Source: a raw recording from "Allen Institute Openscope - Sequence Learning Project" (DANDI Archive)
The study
Head-fixed mice on a running wheel passively watch three 2 s natural movie clips (A, B, C) while two-photon microscopy images four visual cortical areas at two depths each. Random-order sessions come before and after training on the fixed sequence A-B-C. The study asks whether neurons come to predict a learned sequence, and whether this is common to several areas.

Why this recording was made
It is one of many, not chosen for what it shows. Awake female mouse 677038 (116 days, Cux2-CreERT2;Camk2a-tTA;Ai93(TITL-GCaMP6f)) has three earlier training sessions on record; this is 6 min into a random-order session. The area is posteromedial visual cortex (PM), 264 µm deep. GCaMP6f in upper-layer excitatory neurons brightens when a cell fires. Left: fluorescence. Right: same field as dF/F against each pixel's median in this clip, black 0% to white +42%, so steady brightness does not show; flickering speckle is noise. 142 frames, about 0.42 s apart, each averaging 4 raw frames; 1.17 µm pixels; smoothed; authors' motion correction only. Onsets (s): A -1.2, 6.8, 32.9, 40.9, 44.9, 46.9, 50.9; B 0.8, 12.8, 14.8, 16.9, 20.9, 22.9, 26.9, 34.9, 52.9, 54.9, 58.9; C 2.8, 18.9, 24.9, 28.9, 30.9, 42.9, 48.9; grey 4.8, 8.8, 10.8, 36.9, 38.9, 56.9. Running speed is 0 throughout.

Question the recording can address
Does fluorescence in this field change during the clip, where and when, and does any change relate to the stimuli?

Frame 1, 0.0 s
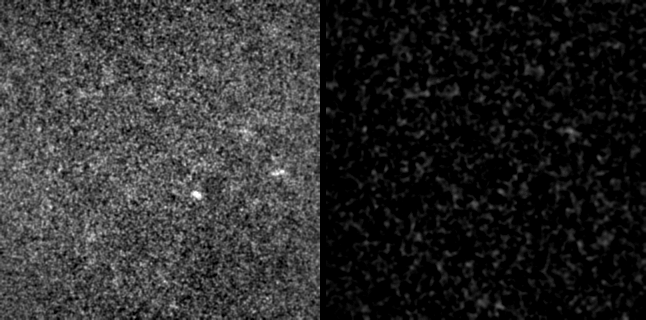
The field is a sheet of posteromedial visual cortex 264 µm down, where Cux2-lineage excitatory neurons of the upper layers carry GCaMP6f among unlabelled interneurons, glia and vessels. PM receives input from primary visual cortex and other visual areas, and its neurons tend to respond sparsely, each to particular features of a scene. Spikes open voltage-gated calcium channels; calcium binds GCaMP6f, which brightens quickly and fades over roughly a second, so this clip can resolve bursts but not single-spike timing. The random order of clips and grey tests whether these cells follow the current movie, or perhaps still carry expectations from earlier training on A-B-C.

Now, 1.2 s into clip A with the mouse stationary, the population is mostly quiet or firing too little to detect: few cell bodies rise above the dim, grainy neuropil. Two compact spots stand out in fluorescence but are nearly absent from dF/F, so their brightness is close to their usual level and is not evidence of a new burst. They may be cells with high resting calcium or heavy indicator expression, or autofluorescent material. A few faint dF/F patches, including one beside a weakly bright structure above the spots, could be weak activity in somata or processes, but one frame cannot separate that from noise.

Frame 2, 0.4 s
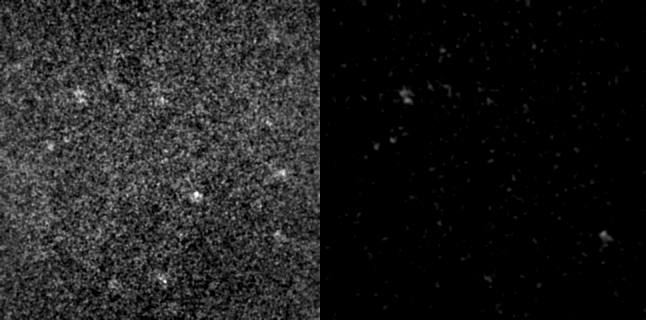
A few scattered cells or processes may have become active late in clip A, 1.6 s after its onset, while most of the labelled population stays below detection. Two soma-sized patches, far apart in the sheet, now stand out in both fluorescence and dF/F, as expected if calcium entered two neurons during brief firing; two smaller spots near one of them could be dendrites or the edges of other cells. Such a scattered pattern fits sparse coding in PM, but one frame cannot link it to the movie.

A small shift in focal depth is a real alternative. Another structure, near the lower edge, appears in fluorescence with little dF/F, so it is near its usual brightness and was unusually dim before. The persistent central spot also changed from a compact oval to a broader body, with a thin strand that may be a neurite. If so, it is more likely a neuron than autofluorescent material. Activity that persists and then decays would favour firing.

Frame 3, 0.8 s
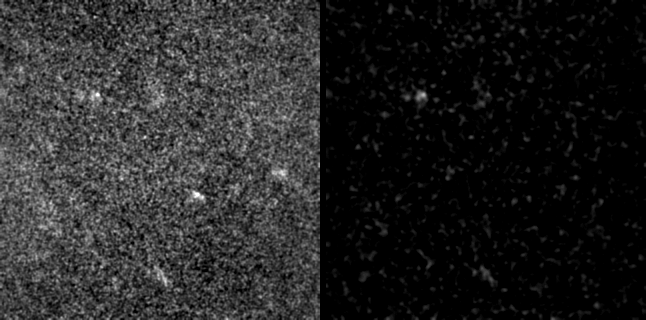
The two candidate neurons of the last note did not stay bright as clip A gave way to B. The one near the lower right fell back into the noise, as did the two small spots, and the upper-left patch faded. GCaMP6f can lose a weak transient in about 0.4 s, so very brief firing remains possible, but the lack of visible decay weakens that reading.

A different compact structure just beside the upper-left patch now rises in both fluorescence and dF/F. It could be a neighbouring cell or process starting to fire, or another part of the same cell. The two steady spots hold their places, arguing against a sideways shift of the whole field, but the structure near the lower edge changed from a spot to a slanted, neurite-like streak, so a small change in depth remains likely.

Clip B is only just starting, so a response to it is improbable, and one local change cannot show anticipation.

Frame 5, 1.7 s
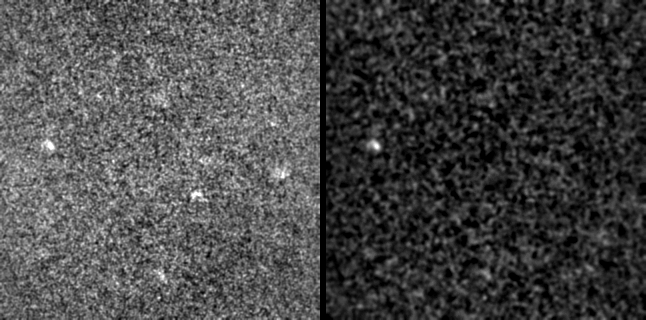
One neuron, or a bright part of one, probably fired early in clip B. A compact spot toward the left side of the sheet was absent at B onset, bright in both fluorescence and dF/F by about 0.5 s into the clip, and still bright at 0.9 s. Rising within one frame and then holding fits a calcium load from a burst or continued spiking better than the earlier one-frame flickers did. The timing allows a visual response, but only if later B presentations recruit the same cell; spontaneous firing or a depth shift could look alike, and the lower structure is still changing shape.

The structure that rose at the end of A dimmed over the same interval to near noise, as a brief transient would. Meanwhile the whole field, noise included, brightened slightly after B began. Such an even lift could be synchronous neuropil input, but light from the screen or a baseline offset would also produce it, so it is not evidence of broad recruitment.

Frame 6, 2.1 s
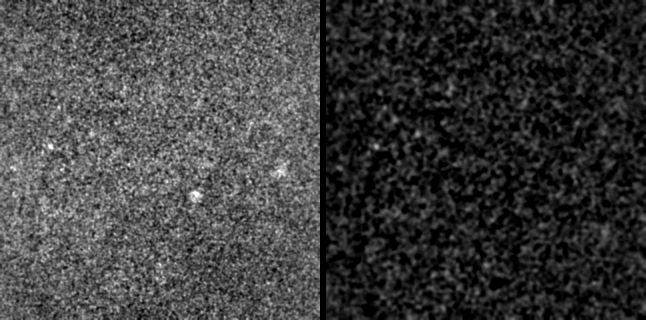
The candidate neuron near the left side of the sheet has probably stopped firing, or slowed sharply, 1.3 s into clip B. Its spot has shrunk to a small, dimmer remnant at the same place in both fluorescence and dF/F. As calcium is pumped out and bound by buffers, GCaMP6f releases it and dims over several tenths of a second, so a bright hold followed by partial loss fits a short burst early in B better than the earlier one-frame flickers did.

Depth movement is still a rival: the lower neurite-like structure has nearly vanished, and the persistent central spot is compact again, while the other steady spot remains in place. No second cell clearly takes over; the faint dF/F points near the remnant barely exceed noise.

The field-wide lift has eased only a little, keeping about four fifths of its rise while the left-side cell lost much of its own. The two therefore follow different courses, and the lift, which could still be screen light or neuropil input, does not explain the cell.

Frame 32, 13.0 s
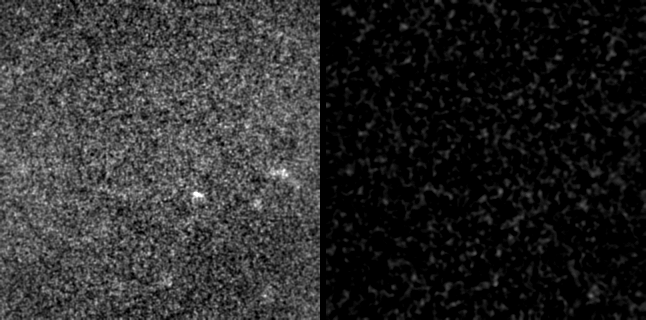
Neurons fired in separate bursts through both clips and grey over these eleven seconds, so activity here does not need a current movie. After a second rise of the left-side cell at 2.5 s, an upper-right cell was bright late in C, at 4.2-4.6 s, and faded as grey began. Late in A, at 7.6-8.4 s, a lower-edge cell and one below the steady right-hand spot rose together, and within 0.8 s so did a neighbour of the first and a soma just above the central spot. The shared timing allows a response to A, if later presentations repeat it.

During grey, the left-side cell rose again at 9.2-10.1 s, so it does not need B. The right-hand cell was strong from 10.1 to 10.9 s, then shrank and was nearly gone by 12.2 s, a plausible GCaMP6f decay after repeated spiking. An upper-left cell faded faster, while the lower structure peaked at 11.3-11.8 s. These staggered courses fit separate firing better than one depth shift.

The central spot was ring-like at 11.8 s, suggesting a neuron with a dark nucleus, so autofluorescence is unlikely. Now, 0.2 s into B, these cells are near baseline and the field is back near its level at the last B onset.

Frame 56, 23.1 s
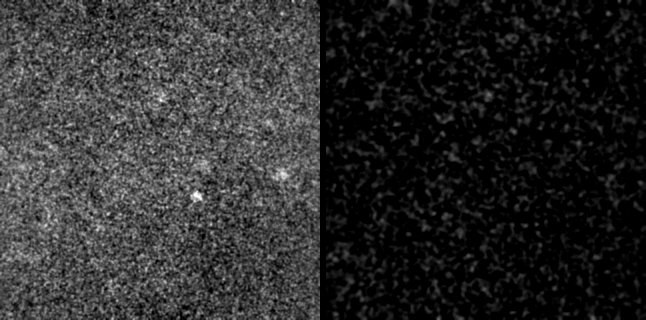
An upper-left neuron probably fired three strong bursts about 1.7 s apart: at 15.6-16.0 s and 17.2-17.7 s, both early in B, then at 18.9 s, just as C replaced B. It dimmed between them, as expected when GCaMP6f releases calcium, and was quiet in the B at 12.8 s, so B alone does not set its timing. The steady right-hand spot itself rose at 18.5-18.9 s, which marks it as a probable live neuron.

Two more then fired in turn. The upper-right cell rose at 20.2 s, late in C, stayed bright to 21.0 s and was gone by 21.9 s, much as it had late in the first C. A cell beside the steady right-hand spot appeared 1.0 s into B, stayed bright at 1.4 s, faded at 1.8 s and is now in the noise. Its neighbour stayed visible, so a short burst explains it better than refocusing.

The left-side cell stayed silent through these Bs, weakening the case that B drives it. In contrast, the field-wide lift came 0.5-1.0 s into every full B here and ebbed before each ended, unlike its flat level in grey. Something tied to the movie must cause it: screen light or synchronous neuropil input.

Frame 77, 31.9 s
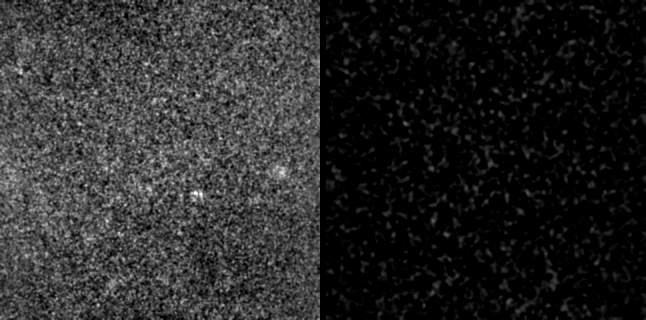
Two neurons probably fired during the first of two back-to-back C clips. The one beside the steady spot near the right edge was bright by 0.9 s into C and held through 1.4 s. The other, a soma just above the persistent central spot, rose to strong brightness between those times. Both faded by 1.8 s and were near baseline in the second C, as expected when GCaMP6f releases calcium after brief bursts. They peaked while the whole field dimmed and their neighbours stayed visible, so neither the field-wide lift nor refocusing explains them well.

Now, 1.0 s into the second C, neither has fired again. The right-hand cell is the one that fired 1.0 s into B at 21.9 s, and it rose weakly at the same phase of the next B, at 24.0 s. It therefore seems neither clip-selective nor reliable, though adaptation to the repeat could suppress it.

The lift also occurs in C, and it keeps its phase: in both presentations the field is bright from about 0.2 to 0.9 s and dims after 1 s, whereas in B it stays bright to about 1.4 s. Each clip thus has its own time course, as expected if screen light reaches the detector, though synchronous input locked to the movie remains possible.

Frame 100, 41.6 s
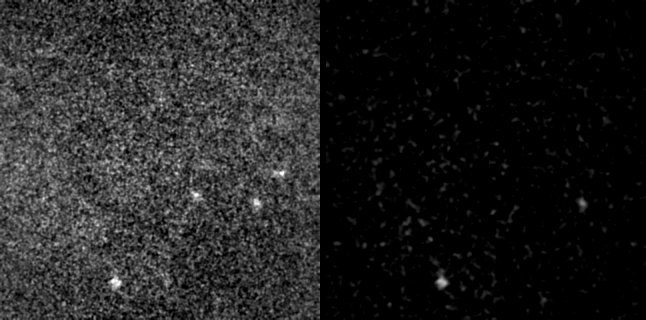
Three neurons fired together during B, in one of the strongest joint events so far. The upper-left cell, the cell beside the steady right-hand spot and one nearer the upper-left corner were all bright by 0.4 s into B (35.3 s) and held for about a second. The upper-left cell had also burst at 34.0 s, in A, and did so again at 37.4 s in grey, so it is in another bout that spans stimuli. Shared drive from B may have recruited the three, but they did not join in other Bs. The upper-right cell fired at 34.0-34.9 s, late in A, so it is not selective for C.

Around the next A, a cell farther down the right side, faintly visible late in grey, brightened briefly at 0.3 s, as did the one below the steady spot. A lower-edge cell rose within one frame and is bright at 0.7 s; it lies over 50 µm from the earlier shape-changing structure. This cell and the one below the steady spot also fired together late in the A at 7.6-8.4 s, a repeat that favours a response to A, but both stayed silent in the A at 32.9 s.

The field stayed nearly flat through grey and dips again in A, as in earlier As, so its slow changes follow the movies.

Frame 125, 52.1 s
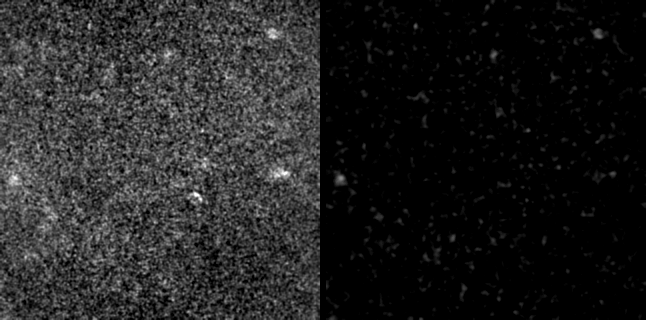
Neurons fired in several groups through these A and C clips. A cell in the lower left was strong from C onset to 0.8 s (42.9-43.7 s), faded, then fired again at 47.1 s together with a neighbour, this time as one A followed another. A cell left of the central spot was bright for most of the A at 44.9 s, with the soma above the central spot joining late. The recurring lower-left cell thus has no fixed clip or phase.

Two neurons then probably fired together late in C. Both were undetectable 1.1 s in; 0.4 s later the upper-right cell and an upper-middle cell had risen while the field was dim, so screen-linked light cannot explain them. The middle cell peaked around A onset and was almost lost by 0.8 s into A, while the right one held longer; both are now faint as calcium clears. Their brightness during A is at least partly carry-over from C.

The upper-right cell has now fired late in three Cs, but also late in two As, so it is not strictly selective. Two of its C bursts were followed by grey or B, so they were not simply anticipating A.

The lower-edge cell was silent in the As at 44.9 and 46.9 s and so far in this one, weakening its suggested response. A left-edge cell, active briefly at 43.3-43.7 s, now brightens again.

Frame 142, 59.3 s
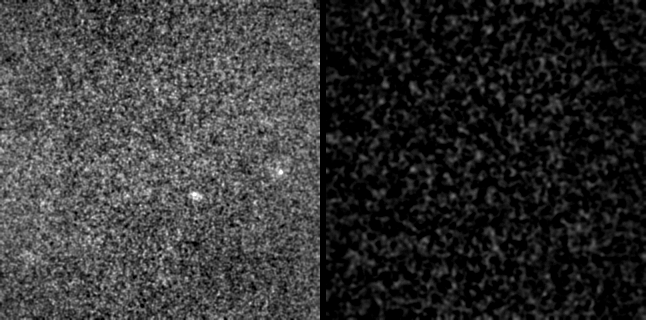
Three neurons fired in turn across the last Bs and grey. The left-edge cell peaked at 52.5 s, late in A, and had faded by B onset. The upper-right cell, still decaying then, fired anew 0.9 s into B and peaked at 1.3 s (54.2 s); having fired late in A and C too, it seems indifferent to which clip is showing.

A lower-left soma began to rise late in the second B, by 1.4 s, so its firing started before grey and was not an offset response. It was strongest from 56.7 to 57.2 s, then dimmed over more than a second to a faint ring, as expected for a soma whose indicator is excluded from the nucleus. This decay outlasts most earlier ones, suggesting a larger calcium load or spikes continuing into grey. The same cell or a close neighbour had also brightened late in the preceding B, at 54.6 s. Both steady spots persisted, so refocusing explains these events poorly.

No cell has clearly joined the new B. The field-wide lift followed both full Bs and is returning in this one, but was absent from the grey between them, where the level stayed almost flat. So far, cell activity is sparse and scattered, with no repeatable link to a clip shown.

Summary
Upper-layer excitatory neurons in PM combine visual input with local cortical input. Spiking admits calcium, and GCaMP6f reports bursts as brightening that fades over roughly a second. In this resting mouse, activity was sparse: at most three or four cells rose together, while most stayed below detection.

A left-side cell fired early in the first B (1.3-2.5 s) and again in grey (9.2-10.1 s), but in no later B. An upper-left cell fired in two bouts, at about 15.6-19 s and 34-38 s. Groups of cells rose late in A (7.6-8.4 s), in grey (10-12 s), in B (35.3-36.6 s, the clearest joint event), around A onset (41-42 s) and late in C (50.4-51 s). An upper-right cell fired in the middle or late part of three Cs, two As and one B. The central and right-hand steady spots persisted, so refocusing does not easily explain the clearest transients, though it may contribute to shape changes.

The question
Partly. Fluorescence clearly changes in single cells, but a reliable link to stimuli is not established for any of them. The best candidates are the lower-edge cell and the one below the steady right-hand spot. Both fired in the As at 6.8 and 40.9 s but not in the other As watched from their onset, and the second also fired in grey. With some fifteen cells followed, two such matches could arise by chance. The upper-left cell's strong events include three early in B (14.8, 16.9 and 34.9 s onsets), but it was silent in the other eight Bs and also fired in A, at C onset and in grey.

The whole-field level, by contrast, follows the stimuli closely: clip and phase account for about three quarters of its variance. It is high from about 0.4 to 1.4 s in B and lower at its end, bright only until about 0.9 s in C, falls after about 0.4 s in A, and is nearly flat in grey. This is almost certainly screen light, not neuropil activity. It adds about the same 55 counts everywhere in the field, whether bright or dim. It can lose most of its rise between two frames. The same course, nearly the same size in counts, also appears in two other sessions of this mouse in PM, one of them while it was running. Nothing here tests learned prediction.

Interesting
The upper-left cell fires in bouts of three bursts about 1.3-2.1 s apart, separated by some 15 s of silence. This could reflect slowly changing excitability that lets visual drive through only at times, or a spontaneous slow rhythm that happens to resemble the clip length. I am confident of the bouts, but not of their cause. Align its events to every onset in the session, shuffle the labels, and compare with pupil size and with long grey periods.

Light from the screen adds a clip-specific signal to every pixel, so untreated traces could make silent cells look visually driven or selective for B. Subtract the local surround, and record with the laser off to measure the leak directly.

The central cell stays bright but rarely changes. Its dark centre when clearest argues against nuclear filling, which in cultured neurons accompanies indicator damage [PMC5904127]; high resting calcium or heavy expression remain possible. The right-hand steady cell is less inert, with one clear burst at 18.5-18.9 s. A z-stack and other sessions could settle both.

